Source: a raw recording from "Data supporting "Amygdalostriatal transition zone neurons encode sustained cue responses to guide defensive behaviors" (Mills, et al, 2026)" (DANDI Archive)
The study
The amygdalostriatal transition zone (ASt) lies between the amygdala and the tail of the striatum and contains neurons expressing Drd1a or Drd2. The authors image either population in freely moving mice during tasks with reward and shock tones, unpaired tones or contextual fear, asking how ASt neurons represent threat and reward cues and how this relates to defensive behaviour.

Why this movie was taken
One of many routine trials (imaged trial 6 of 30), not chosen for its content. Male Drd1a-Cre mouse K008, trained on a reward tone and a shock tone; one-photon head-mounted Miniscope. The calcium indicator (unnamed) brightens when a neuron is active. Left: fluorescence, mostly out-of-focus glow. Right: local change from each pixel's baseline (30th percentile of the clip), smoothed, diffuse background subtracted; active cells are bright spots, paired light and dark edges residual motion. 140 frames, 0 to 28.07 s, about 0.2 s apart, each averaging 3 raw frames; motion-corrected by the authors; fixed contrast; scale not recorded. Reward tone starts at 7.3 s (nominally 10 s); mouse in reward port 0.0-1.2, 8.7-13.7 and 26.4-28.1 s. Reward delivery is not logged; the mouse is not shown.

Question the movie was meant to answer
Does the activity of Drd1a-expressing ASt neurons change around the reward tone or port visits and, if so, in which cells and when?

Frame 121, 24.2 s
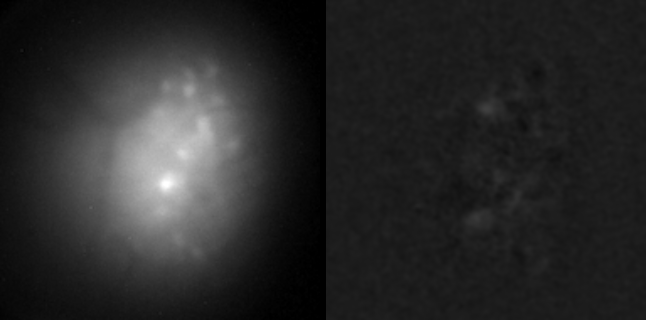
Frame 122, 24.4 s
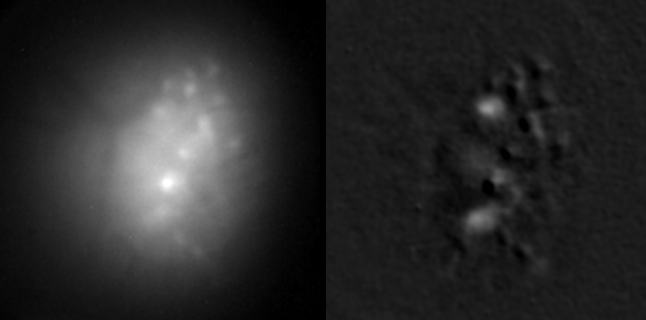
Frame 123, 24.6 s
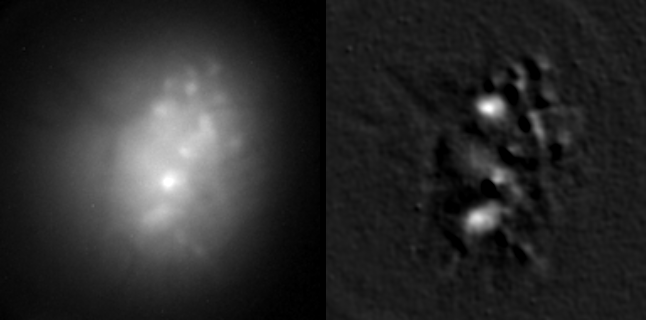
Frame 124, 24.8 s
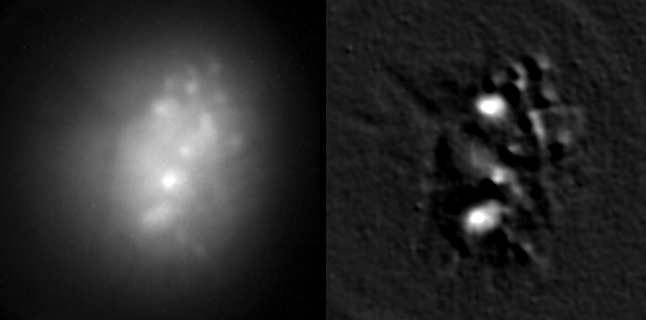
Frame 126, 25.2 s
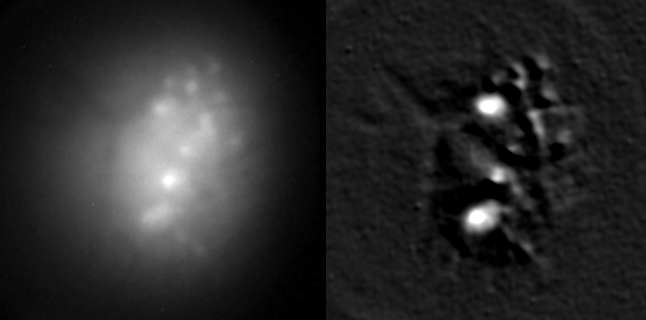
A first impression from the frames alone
Two separated Drd1a sources rise and peak together about 2 s before an approach to the port. Both are faint at 24.2 s, strengthen in step, peak by about 25.0 s and then fade, unlike the staggered bursts around the tone. The tracked body was still at onset and moved fastest only from 25.2 s, so a shared drive linked to preparing the approach is possible. Both sources are broad, so each may be more than one cell or lie out of focus. The simultaneous displacement and glow leave a partial focus contribution open.

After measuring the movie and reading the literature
Two glowing spots fire together, just once
In a mouse brain region between amygdala and striatum, two separate bright spots lit up at the same moment about two seconds before the mouse entered a reward port, but this was seen once, not before the other filmed approach, so a link to planning the approach is untested.

The tests that would establish approach preparation cannot be run: the other trials of this session are not available, and speed is known only in 1.4 s bins. The one within-clip test went against a general movement signal. Of three speed bins of at least 30 px/s, one had the event; of two filmed port approaches, one did.

The co-rise itself is real, as one event. Both sites leave baseline in the same 0.2 s frame, climb alike and peak at 25.0 s. Image motion cannot make it: shifting the quiet image by the measured displacement darkens the bottom site and brightens the top by under 6 grey levels, against rises of about 39 and 48. The rise also stands in the frames as delivered. The change panel, with its baseline subtraction and three-frame smoothing, was not needed. Averaging three raw frames does mean that lags below about 0.2 s are invisible, so simultaneous means within one frame. A 28 s excerpt also hides how often the pair fires.

Three corrections. A diffuse glow between the sources starts in the same frame and fades sooner; it was absent at three other onsets, though weaker glow occurs elsewhere in the clip. The top site fires again at about 27.1 s, after port entry, without the bottom; that rise is smaller in area and displaced, so the site probably holds more than one cell. The image shift is not evidence of head movement: compact marginal specks move with the tissue. Whether registration added it I could not prove or reproduce. The brightest neuron is clipped and cannot serve as a focus control.

Against a shared drive: some pair coincides within 0.2 s in 20-26% of random arrangements, and the bottom joins only one of the top site's two large rises. Similar pairs occur in an unpaired control and possibly in another while the mouse was still. For it: the diffuse component joins in the same frame, though I picked that out afterwards.

Nearest known work opened is PMC12844889: D1 co-activity with spatial coordination peaking at movement onset in dorsolateral striatum. What is left is one example in ASt. The source paper, in passages read, reports no relation between ASt spiking and reward behaviour and argues against motor coding. I judge the co-activation seen, a shared event likely, its cause and any preparatory role untested.

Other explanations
1. Motion or focus artefact as the whole cause: about 0.03. Shifting the quiet image by the measured displacement changes the top by at most +5.8, the bottom by -8.3 (a darkening) and the glow by -1.6, against observed rises of about 39, 48 and 16. An unsaturated standing cell (g1) changes by at most 1.4 after alignment. Caveat: the brightest neuron is clipped at 255, so it cannot report brightening.
2. Chance coincidence of independent cells: about 0.25. With 6-7 onsets in 28 s, some pair falls within 0.2 s in 20-26% of random draws. The diffuse component lowers this, but I chose it after seeing the event.
3. Real scope or head movement alongside the activity: about 0.25. Compact specks in the dark margins move nearly as the tissue does (about -3.6,+2.4 against -3.8,+3.0 px at frame 125). If they sit on the sensor, the shift was added by the rigid registration step; if on lens or implant, real scope motion remains. Not resolved.
4. Registration pulled by the bright sources: not reproduced; my filters gave about 0.6 px or less, and the horizontal prediction failed out of sample.
5. Spontaneous, post-tone or expectation-related shared event without motor role: about 0.45, inseparable from preparation here. (Item 3 concerns the shift and can hold together with 2 or 5.)

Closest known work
Nearest: PMC12844889 (opened by passages): D1 direct-pathway neurons are co-active, more so when close together, with spatial coordination peaking at movement onset. Same: D1 co-activity near movement in mice. Differs: dorsolateral striatum, many cells, shuffles, 5 mice. Left as new: only that one such event is seen in ASt, between separated sources, before a port entry.
PMC12721179 (opened by passages): dorsal striatal units ramp hundreds of milliseconds before self-paced walking; electrophysiology.
PMC13418543 (opened by passages): dorsolateral D1 and D2 cells around self-paced and cued lever presses; two-photon.
PMC5786099 (not opened; search abstract only): dorsomedial D1 and D2 coding of reward and movement.
PMC13592531 (source, opened by passages): no relation of ASt spiking to reward behaviour.

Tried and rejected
Motion or focus as the cause: rejected. Earlier co-activity of the same pair at clip start: both sites weakly raised (2.2, 2.6), but the bottom footprint lies about 9 px up and 13 px right of the event's, so not clearly the same source. Source-driven misregistration: not reproduced. Sensor-fixed speck pattern across movies: best match only 3-4 specks. Census of the change panel: several 24.6 s onsets are shift edges and were discounted. Chance test covers only onset times within this clip. Striped-movie test mostly flags motion.

